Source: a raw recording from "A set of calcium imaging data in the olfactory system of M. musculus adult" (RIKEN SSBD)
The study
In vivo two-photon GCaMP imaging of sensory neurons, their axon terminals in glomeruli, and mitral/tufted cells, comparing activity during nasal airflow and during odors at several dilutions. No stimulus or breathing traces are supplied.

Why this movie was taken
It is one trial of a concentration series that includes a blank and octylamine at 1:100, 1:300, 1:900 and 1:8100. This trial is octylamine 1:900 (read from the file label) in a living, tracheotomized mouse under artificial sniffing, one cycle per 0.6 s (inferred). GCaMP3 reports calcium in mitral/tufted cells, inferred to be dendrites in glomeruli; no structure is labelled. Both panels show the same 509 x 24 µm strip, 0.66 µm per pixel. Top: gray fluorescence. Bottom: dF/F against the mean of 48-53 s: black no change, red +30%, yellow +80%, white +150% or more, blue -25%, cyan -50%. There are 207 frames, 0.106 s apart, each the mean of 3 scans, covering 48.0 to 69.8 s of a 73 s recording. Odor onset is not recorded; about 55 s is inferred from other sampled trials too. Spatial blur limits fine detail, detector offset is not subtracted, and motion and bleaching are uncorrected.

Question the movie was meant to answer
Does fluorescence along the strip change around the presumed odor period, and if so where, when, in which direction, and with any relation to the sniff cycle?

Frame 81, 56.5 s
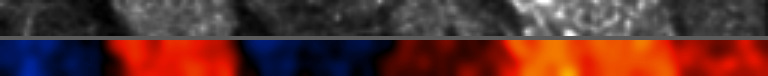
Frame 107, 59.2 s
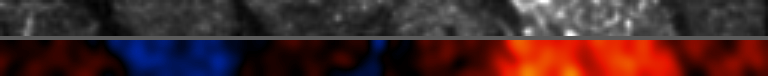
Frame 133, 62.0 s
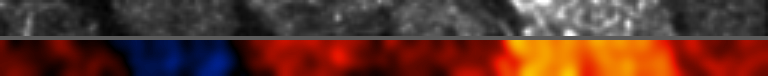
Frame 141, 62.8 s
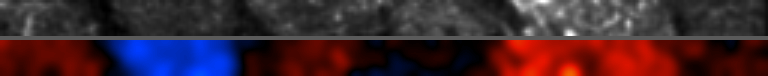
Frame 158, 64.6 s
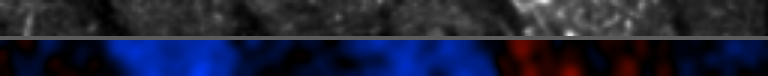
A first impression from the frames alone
One glomerulus goes from excitation to deep suppression to overshoot, possibly tracing a non-monotonic concentration response. Seen: mitral/tufted tufts here jump with the first response sniff (+29% at 56.5 s, +43% at 57.1 s). They lose height sniff by sniff, sink to -24% at 63.5 s while the brightest glomerulus is still raised, then swing up to peaks of +21-24%, about twice the pre-odor +10%. The 0.6 s rhythm survives throughout. Suppression takes about 6 s to reach its deepest point, but peaks are positive again within about two sniffs of it. Established: local inhibition, reduced sensory release, adaptation and odor antagonism at receptors can all suppress tufts. Inference: if this glomerulus is excited by low and suppressed by high octylamine, a rising and then falling concentration in the nose would give excitation, suppression and excitation in that order, with no rebound mechanism. Rebound after inhibition and recovery from sensory adaptation remain alternatives. The earlier notes say that the 1:300 and 1:8100 trials repeat the sequence and the blank lacks it.

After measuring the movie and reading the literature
Odor excites, silences, then boosts one glomerulus
In three of four odor trials in one mouse, one relay unit of the smell center brightened when odor arrived, dimmed below its resting level, and then settled above it for several seconds; the most dilute trial dimmed it most, so a simple 'weak odor excites, strong odor silences' rule does not explain it as labelled.

What cannot be settled comes first. No odor waveform, sensory input imaging, drug or repeat trial exists here, so the cause is untested.

What is seen is firm but narrow: one glomerulus, one mouse, 3 of 4 odor trials. At rest its mitral/tufted dendrites follow the artificial sniff by about ±20%. With octylamine 1:900 the cycle mean jumps to +62%, crosses zero at 59.4 s, reaches -34% at 63.2 s, recrosses at 65.4 s and ends at +18%. Sniff peaks end at +42% against +19% before odor. 1:300 and 1:8100 repeat the order of events; 1:100 does not, staying excited through the odor and ending at +2%. In the blank this glomerulus stays within -8 to +6%.

Averaging of three scans, display scaling and missing motion correction change the sizes but are unlikely to have made the sequence: the gray and colour panels agree in time (r = 0.99), four sub-blocks agree, shift is at most 0.2 pixel, and other glomeruli move the opposite way late. The quick 'two-sniff' recovery is partly a counting effect, since peaks are positive even at rest.

The blank's neighbours respond until about 61.6-62.0 s, which suggests when odor ended. Suppression bottoms at 61.97, 62.5 and 63.2 s, so release near odor end is plausible, least clearly in 1:900.

The concentration-retrace idea predicts most excitation in the most dilute trial. By label the reverse holds in all four trials: +37, -8, -14 and -48% at 61 s from 1:100 to 1:8100. In its favour, 1:100 shows on/off double peaks, and the strong neighbours' responses at 1:8100 leave room for labels that do not track delivered dose.

My preferred reading is a biphasic odor response with reduced excitatory drive or bulbar inhibition; I cannot separate them. Published work links such suppression to reduced glutamate. My own test of a lost airflow response went against it as a general rule: sniff amplitude fell merely in proportion to brightness in 1:900 and nearly so in 1:300, and further only in 1:8100, where unknown background could reverse the result. The late elevation may be rebound, lingering odor or after-activity: it does not scale with suppression depth, and the brightest glomerulus rises with it in 1:900 and 1:300.

The nearest opened paper (PMC8474650) already reports polarity changes and off responses in tufts; rebound after odor inhibition is also in print. What remains is this combined sequence around one odor. The source paper could not be opened and may plot it.

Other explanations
1. Non-monotonic concentration retrace (the reader's idea), about 12%.
Against: at 61 s G is +37, -8, -14, -48 in 1:100, 1:300, 1:900, 1:8100; by label, dilution deepens suppression in 4 of 4 trials. In 1:900 G is at its minimum when mid has its late burst (+45 at 63 s). The late state is a plateau to the end of the record.
For: 1:100 has on/off double peaks (bright +110, +29, +109; G +76, +35, +54), as a retrace predicts. The labels may not track delivered dose, since bright and Gr respond most in 1:8100; with dose reversed the idea would fit better. Neither can be checked.

2. Lateral inhibition, about 35% as main cause of suppression.
For: G is lowest in the trial where bright (+200) and Gr (+147) are strongest.
Against: within trials G falls while bright falls (r = 0.91-0.99 at 57.5-62 s in 3 of 3; smoothed traces, so not independent points). In 1:100 left is +84 while G stays +35 to +40. In the blank Gr and bright rise about 50% with no suppression of G. Slow or thresholded inhibition could still fit.

3. Post-inhibitory rebound for the overshoot, about 30%.
For: only the three suppressed trials overshoot clearly.
Against: size does not scale with depth (-57 to +13; -34 to +18; -33 to +19), and bright, not suppressed then, rises in parallel in 1:900 and 1:300 (r = 0.95, 0.98, smoothed).

4. Lingering odor or after-activity plus recovery for the overshoot, about 45%.
For: bright stays +105 to +112 at 62.5-69 s in 1:8100; its pre-odor level relative to mid is 1.25-1.27 in blank and 1:8100 but 1.78-1.98 in the other three.
Against: a rising late signal is not what clearing odor alone gives; G relative to mid hardly differs before odor (1.50-1.68); trial order is unknown.

5. Motion, bleaching, averaging or display artefact, under 3%. Gap background beside G rises by up to about 50% in 1:900 but is only about a tenth as bright as G.

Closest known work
Nearest: PMC8474650 (opened in passages): two-photon mitral/tufted glomeruli; 62 of 500 output measurements have complex dynamics, including on/off (28), off (2), off followed by suppression (2), suppressed (9), and increase turning to suppression over repeated pulses (18). Same: polarity change and off activity in tufts. Differs: the reversal is across pulses; the passages read describe no excitation, suppression and lasting overshoot around one odor under artificial sniffing. That sequence in one glomerulus, 3 of 4 dilutions, is all that is left as new.

PMC8059884 (opened in passages): glutamate on mitral/tufted dendrites is biphasic in 26 of 748 pairs; calcium suppression nearly always comes with reduced glutamate. Same: sign reversal within an odor. Differs: no post-odor overshoot in the passages read.

PMC3578271 (opened in passages): odor-inhibited juxtaglomerular neurons rebound above prestimulus firing in 4 of 7. Same: overshoot after inhibition. Differs: cell type, spiking.

PMC11908152 (opened in passages): nearly half of mitral/tufted glomeruli rise then fall with concentration. Same: non-monotonic coding. Differs: across doses; it says the decrease is not rapid adaptation.

PMC8578712 (opened in passages): mitral/tufted suppression survives GABA-B block and is lost with APV+NBQX. Relevant to cause only.

PMC4585128 (abstract only): habituation of glomerular output reflects reduced peripheral input.

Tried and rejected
- Airflow gain loss as a general feature: rejected on my own test, 1 of 3 trials and background-dependent. My first draft had used the fall in raw amplitude as support.
- Drift, saturation, repeated frames, bleaching: rejected.
- Blank as a clean negative for the whole strip: rejected; Gr and bright reach +48 and +52, though G does not respond.
- Inhibition from the left territory alone: rejected by 1:100.
- Trial order from image similarity: ambiguous; 1:300, 1:900, 1:8100 cluster, blank pairs with 1:100.
- Sniff-phase shift in G: seen, but the blank drifts about 10 degrees and bright also shifts, so no claim.

